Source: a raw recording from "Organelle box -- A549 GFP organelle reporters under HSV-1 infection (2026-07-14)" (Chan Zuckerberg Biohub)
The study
Live A549 human lung adenocarcinoma cells, each well carrying one GFP-tagged organelle marker, are left uninfected or infected with mCherry-tagged herpes simplex virus 1 at MOI 3 and imaged every 3 h on a spinning-disk confocal. Many fields were collected; this was not selected for what it shows.

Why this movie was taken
It is one uninfected control field. Top left: GFP, labelled ATG101 (autophagosome formation sites) by the archive, but this name is doubtful; the pattern matches EDC4 (P-bodies) on other plates, so lines may have been swapped. Top right: label-free phase, one plane. Bottom left: the virus's mCherry channel, one plane; no virus was added here. Bottom right: Hoechst (DNA), one plane. Seven frames at 0, 3, 6, 9, 12, 15 and 18 h after virus was added to the infected wells; 0.351 µm per pixel. GFP is a maximum projection that may not span the cells' full depth. Fluorescence uses gamma 0.7 and fixed contrast; the brightest parts can saturate. Bleaching, drift and focus are uncorrected. Cells can move, divide or detach unseen between frames.

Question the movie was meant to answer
Without infection, how do the GFP pattern, cell shape, cell coverage and nuclei look over 18 h, as a baseline for the infected wells?

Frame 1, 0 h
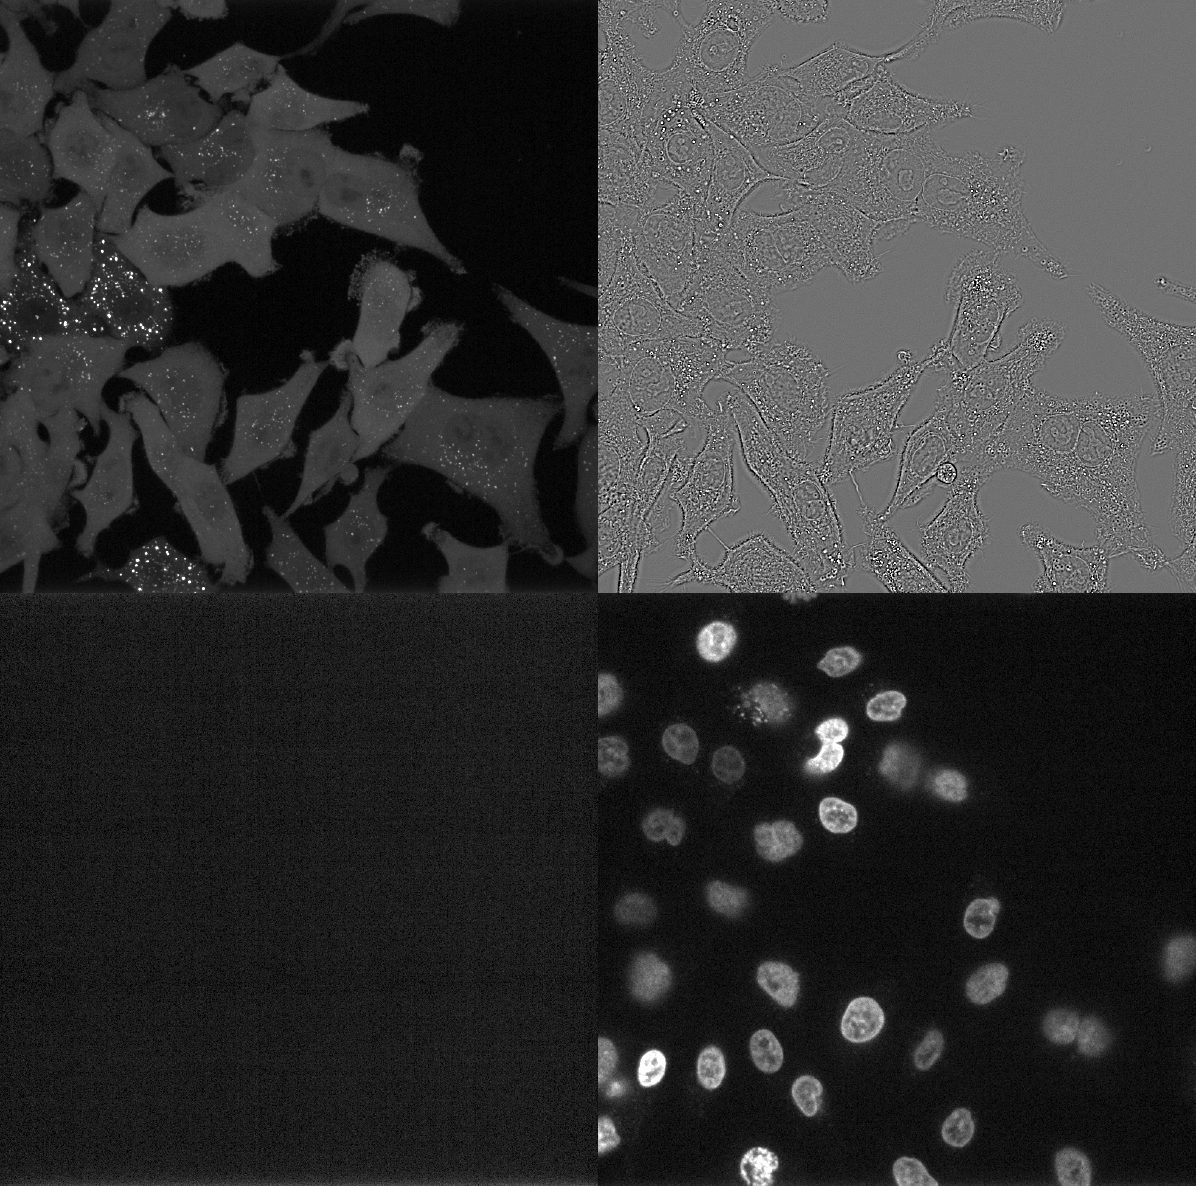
These A549 cells, a lung adenocarcinoma line, are the uninfected baseline against which the HSV-1 wells will be read. If the GFP marks EDC4, it reports P-bodies, RNA-protein condensates that hold mRNA-decapping machinery and exchange with a diffuse cytosolic pool. If it marks ATG101, it reports the ULK1 complex, which moves from the cytosol to autophagosome formation sites when autophagy starts (PMC11339336). Both predict spots over a haze, so this frame alone cannot settle the identity.

The culture is healthy-looking and subconfluent: spread, spindle or polygonal cells touch in a loose sheet covering a little over half the substrate and extend tapered protrusions into the open part. Most carry many small GFP puncta over diffuse cytoplasm. Two neighbours at the left edge and one cell at the bottom hold far larger, brighter spots, but their haze is only about 60% as bright as in other cells. They therefore hold more of the protein in condensates, in a different cell state or line, rather than simply expressing more. That bottom cell also has coarsely clumped chromatin, which could be early mitosis or stress.

Most nuclei are smooth interphase ovals with dark nucleoli. A few are lobed, one broad cell appears binucleate, and one nucleus has conspicuous Hoechst specks beside it, so irregular nuclei exist here without virus. Some dim nuclei are simply out of the plane. The mCherry channel shows no signal above background, as expected.

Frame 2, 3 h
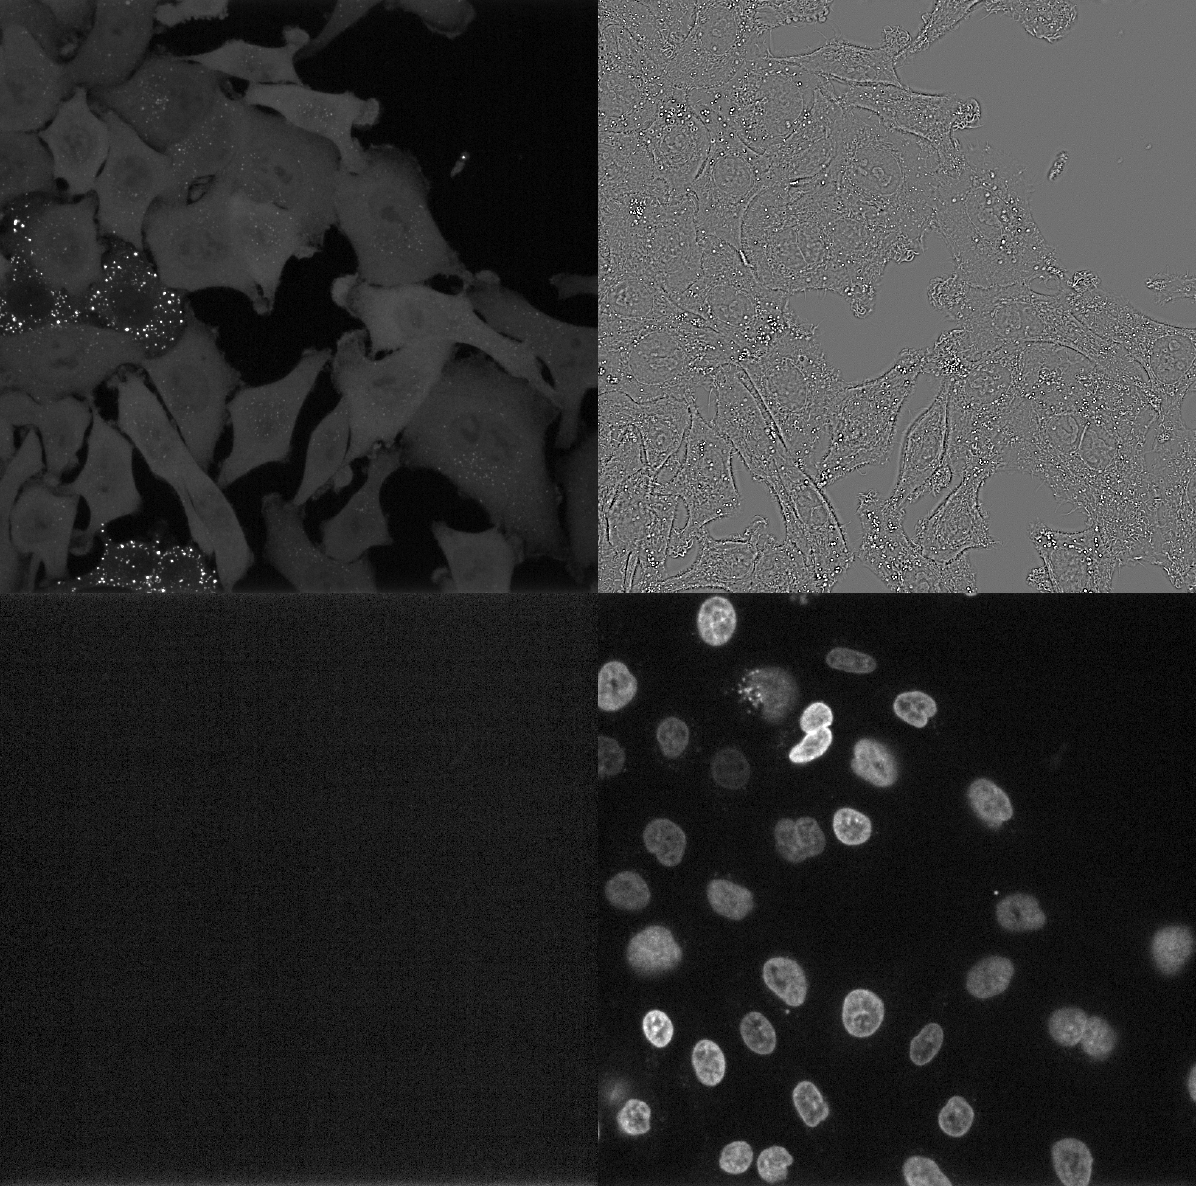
Most cells lose their small GFP puncta: across the ordinary cells the number of distinct spots per area falls about fourfold, while the cytoplasmic haze remains. The spots do not visibly feed that haze, which itself dims by about a fifth in ordinary and spot-rich cells alike, perhaps because spreading cells thin or the imaging changed. The spot-rich left-edge neighbours and bottom cells keep their bright condensates at nearly the same density, so bleaching or focus alone is unlikely to explain the loss, though it may hide faint spots. If this is EDC4, P-bodies are probably dissolving as mRNA returns to translation after handling; if ATG101, autophagosome initiation may be subsiding. Nothing here reports translation or autophagy directly.

The bottom cell with clumped chromatin has probably divided. Two small nuclei now occupy its place, each surrounded by bright puncta, which favours mitosis over stress and suggests the punctate state passes to daughters.

Cells also spread and migrate, raising coverage from about 57% to 69% and narrowing gaps; the compact central cell appears to have elongated and reached its right-hand neighbours. The bilobed nucleus and Hoechst specks persist without virus, and no cell shows clear mCherry.

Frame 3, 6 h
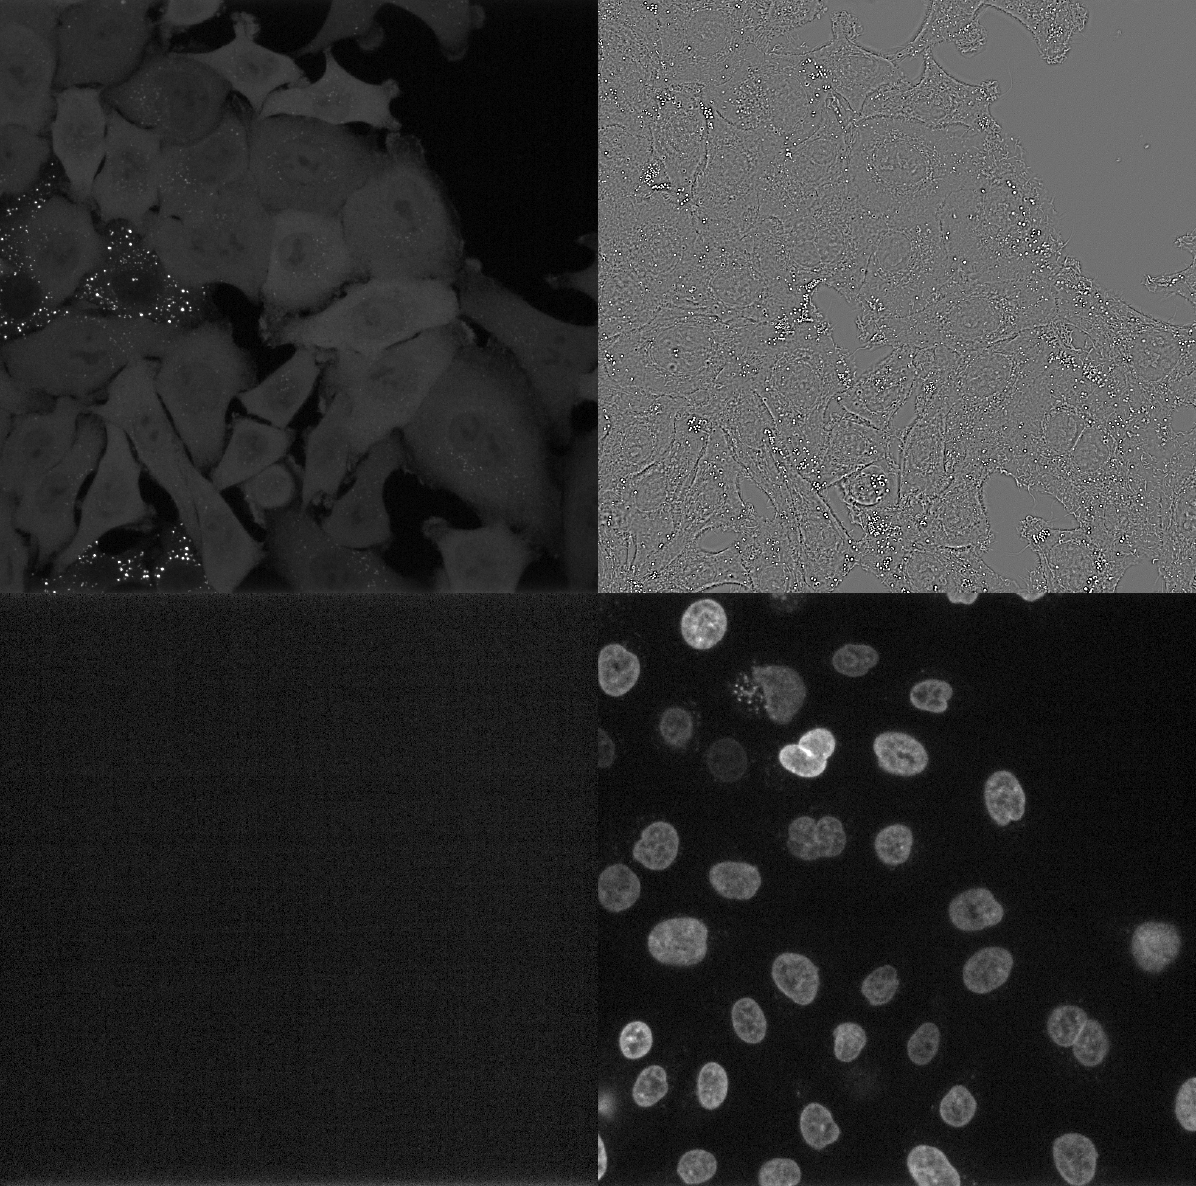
The uninfected sheet keeps growing and closing its gaps. Cells spread and crawl into the central space, leaving only a small opening, and phase shows flatter, more continuous contacts.

One cell below the centre has very probably divided: its single large, bright nucleus is replaced by two smaller, dimmer ones, each in a compact cell with diffuse GFP. Nearby, a small rounded cell has appeared with only a faint Hoechst haze, so its DNA lies mostly out of plane; it could be entering mitosis, loosely attached or dying.

Small GFP puncta stay sparse in most cells, while the left-edge neighbours keep theirs. The bottom pair's nuclei move apart and bright spots persist around them, consistent with the earlier division. Punctate and diffuse states therefore look stable over hours, probably set cell by cell.

The Hoechst specks now fill a dent in their nucleus, perhaps a crowded perinuclear compartment such as lysosomes. Lobed nuclei persist and mCherry stays at background.

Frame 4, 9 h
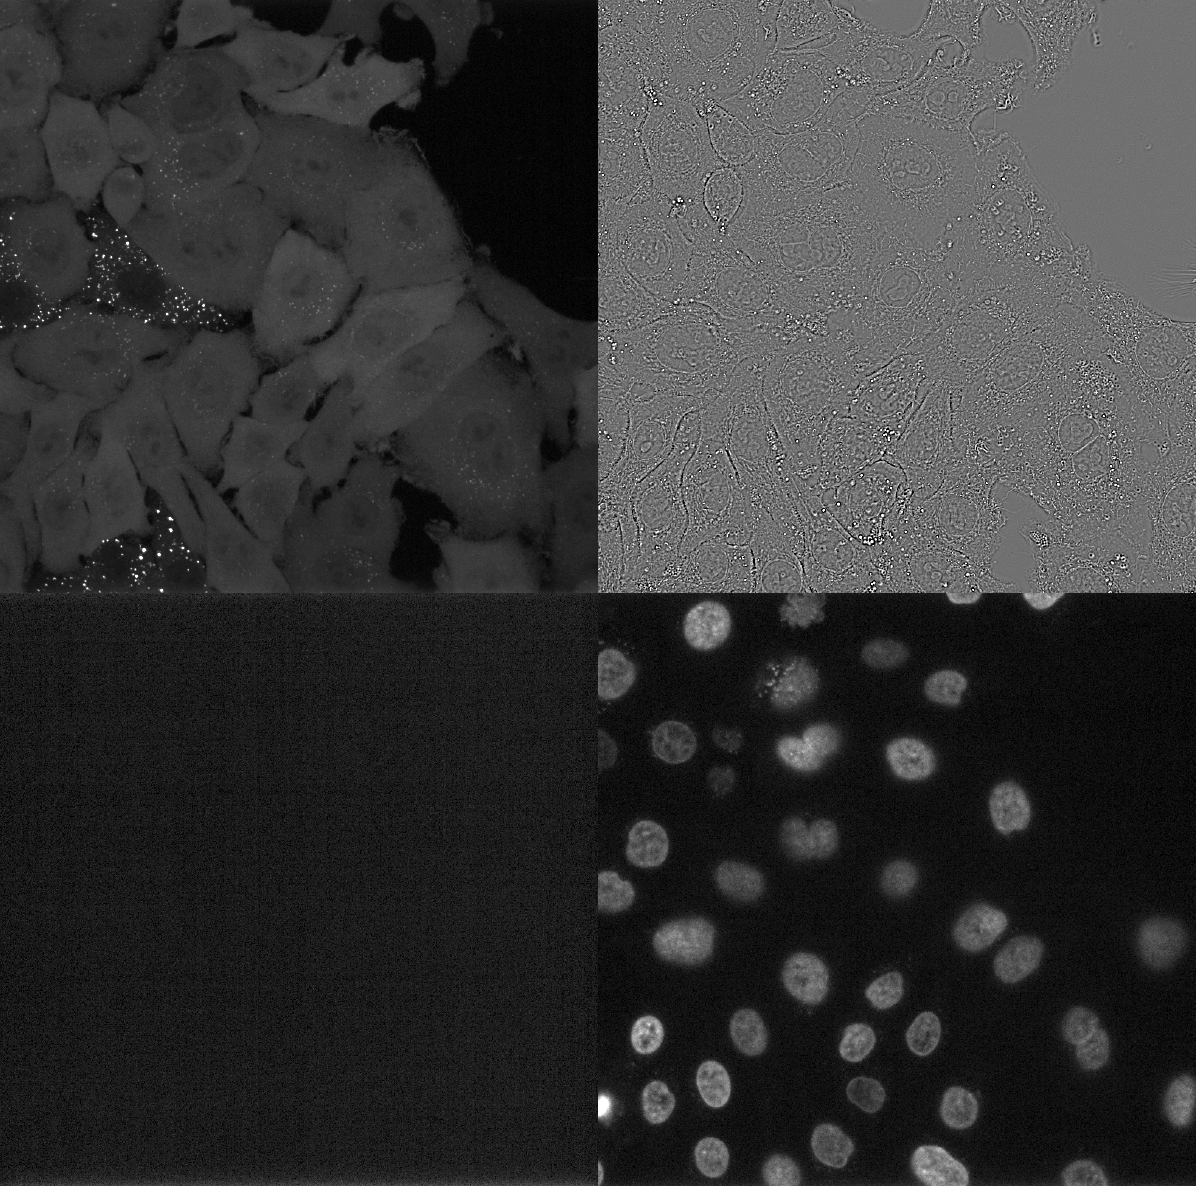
The uninfected sheet keeps proliferating and now seals its central opening, as neighbours spread into it and make continuous contacts. Just above the spot-rich left-edge pair, a cell has very probably divided: its single dim nucleus is replaced by two small, uneven nuclei in two compact, teardrop-shaped cells, probably still re-spreading. Both daughters have diffuse GFP.

The rounded cell below the centre has flattened and now shows one smooth oval nucleus, so it was viable and probably still attaching or spreading. At the top edge, the knobbly nucleus now in view matches lobed fragments seen there since 0 h, so it is more likely multilobed than in prometaphase. Very bright, compact DNA at the left edge could be mitotic, but an out-of-focus bright body has lain near there since 0 h, which favours pyknotic DNA of a dead cell.

Small GFP puncta return only slightly, in a few cells such as the large right-hand cell and the cell with the bright lobed nucleus. The sheet stays far below its starting density, and the haze brightens by about a quarter in both cell types, so imaging or depth coverage may explain part of this. The punctate and diffuse states therefore still look stable, with small fluctuations among ordinary cells. mCherry remains at background.

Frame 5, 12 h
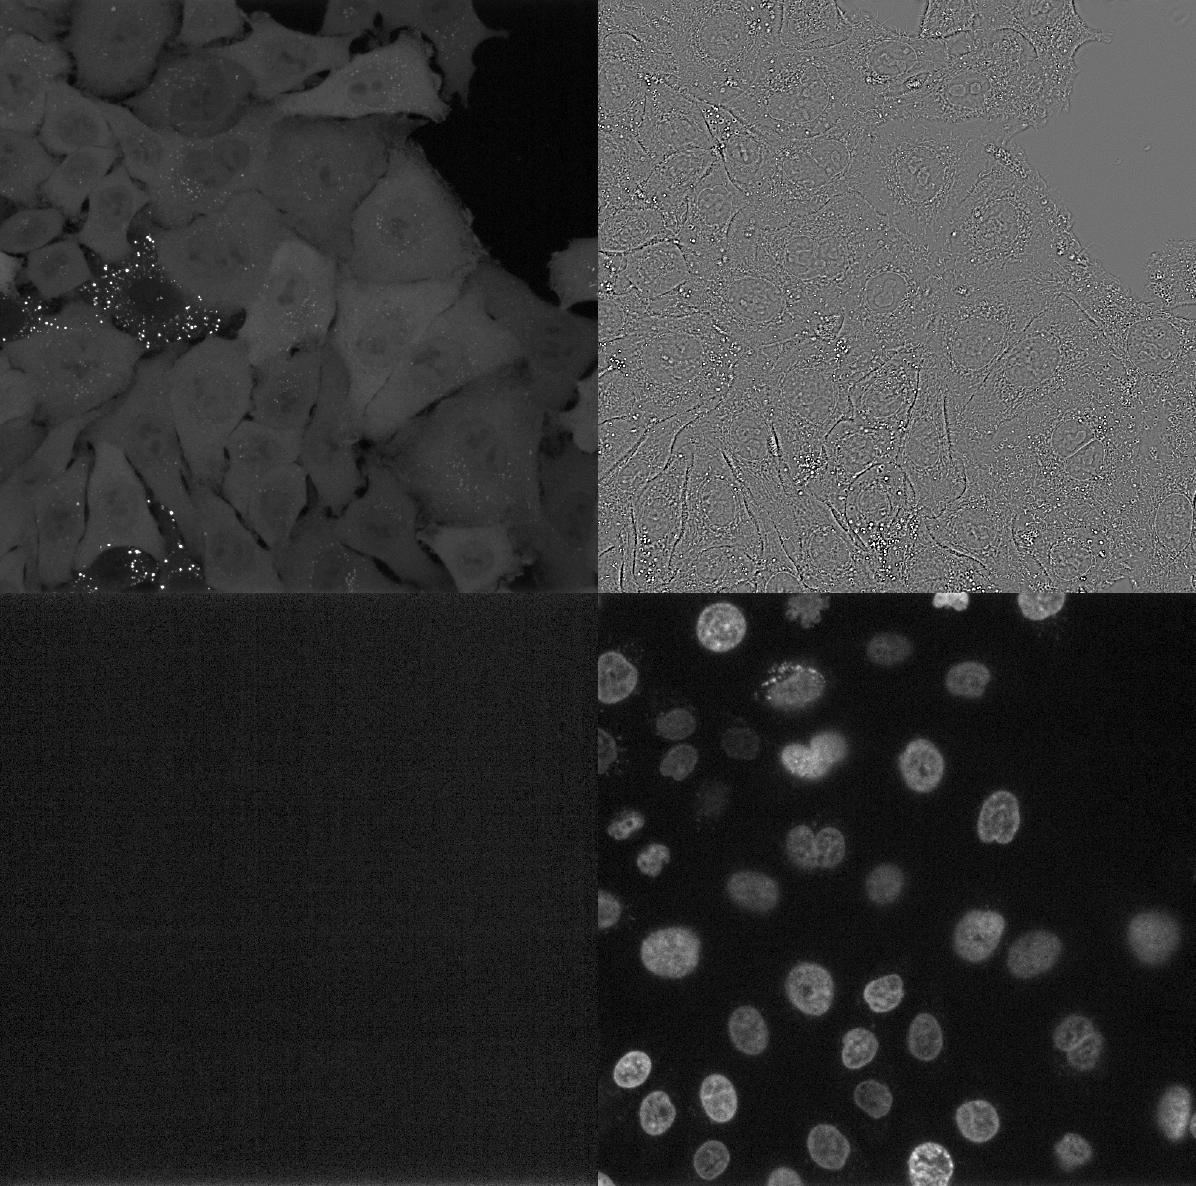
The uninfected sheet keeps dividing. Two more cells have very probably completed nuclear division near the left edge: each single nucleus is replaced by a close pair of smaller ones. The pair just above the spot-rich cells is still crumpled, in two compact cells separated by a gap, suggesting the more recent exit. Both parents and all four daughters have mainly diffuse GFP, whereas the spot-rich cells at the left and bottom keep bright condensates, so these differences probably track cell lineage or state. Elsewhere small puncta stay sparse, and the elongated cell near the top has almost none. At the bottom edge another cell's chromatin has become bright and coarsely stranded inside a rounded nucleus, as in prophase, with its GFP puncta gathered beside it.

The daughters seen earlier are flattening into the sheet, with larger nuclei. Neighbours have filled the lower gap, while the upper-right space stays open.

The knobbly top-edge nucleus is unchanged, so it is probably multilobed rather than in prometaphase, which normally ends sooner. Paired nuclei remain tightly apposed, supporting binucleate cells. The Hoechst specks now arc along one side of their nucleus, fitting a perinuclear compartment. mCherry stays at background.

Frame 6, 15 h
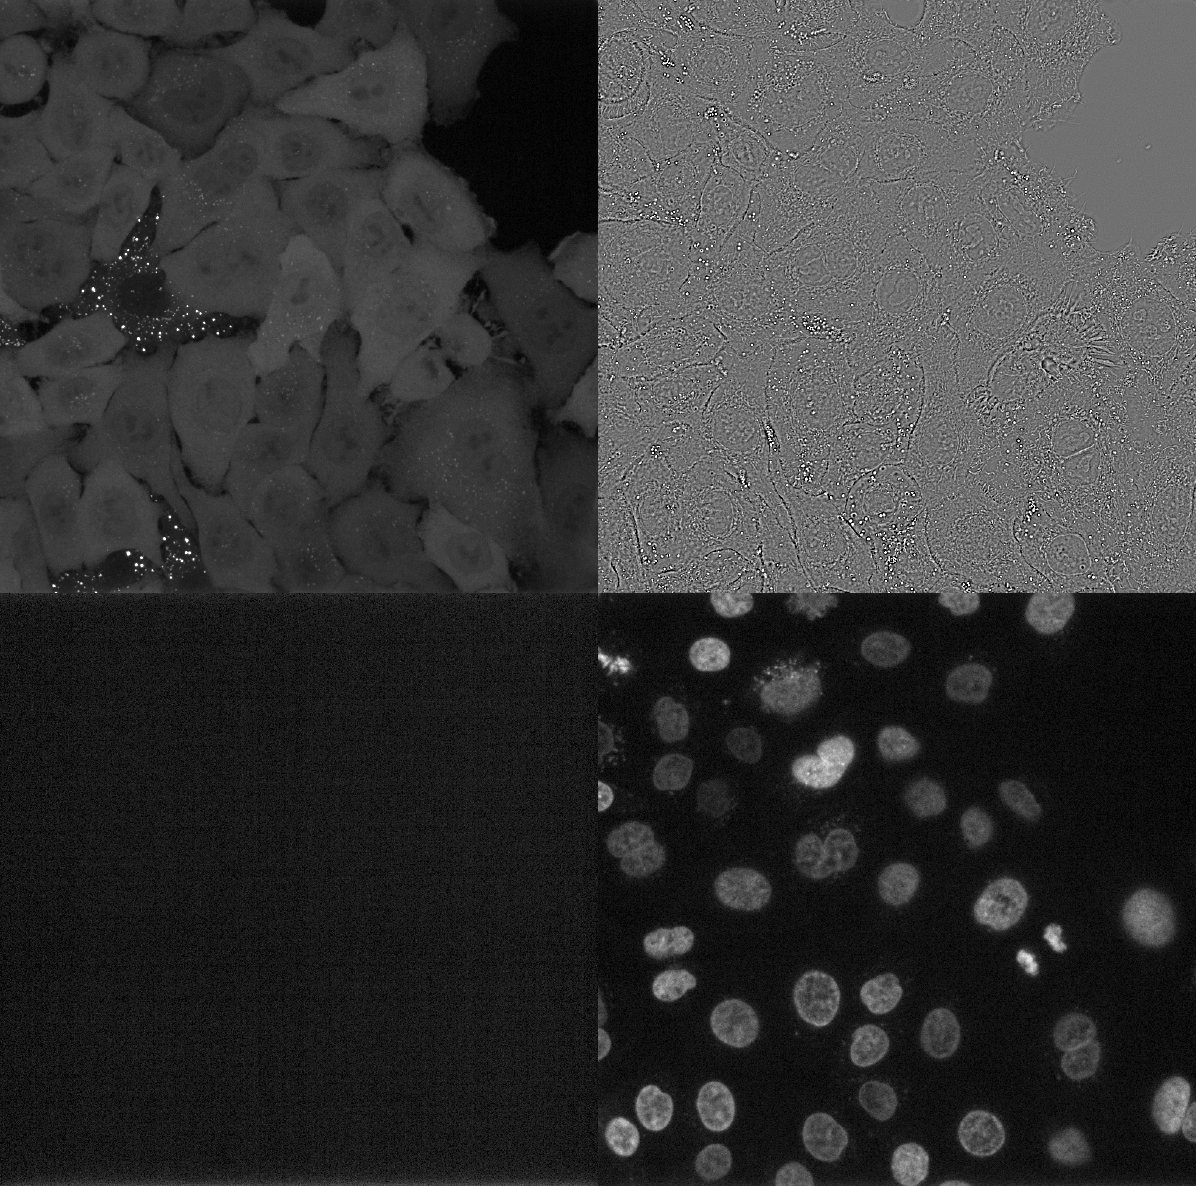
The uninfected sheet goes through a burst of division. Right of centre, one cell is caught in late anaphase or telophase: its nucleus is replaced by two small, bright, compact chromatin masses in two small cell bodies. Fibres in phase and fresh gaps around them are probably retraction fibres left by mitotic rounding. Two neighbours above it have very probably divided, since two nuclei become four, and so have the large cell just below the left spot-rich cell and the very large cell at the upper left. The prophase-like cell at the bottom now shows a smaller smooth nucleus and a second at the frame edge, so it probably divided too. At the left edge, a rounded cell with bright, ragged chromatin appears to be in mitosis.

The crumpled pair above the spot-rich cell now lies tightly apposed in what looks like one broad cell, with no gap between them. This qualifies the completed division noted at 12 h: cytokinesis may have failed, which could explain the other binucleate cells, although a thin seam could be missed.

New daughters carry mostly diffuse GFP, but the pair below the spot-rich cell and the left-edge mitotic cell have small puncta clustered over their DNA. The spot-rich cells keep their large condensates. Hoechst specks spread around their nucleus and now also flank a binucleate cell, so they are a virus-independent feature. mCherry stays at background.

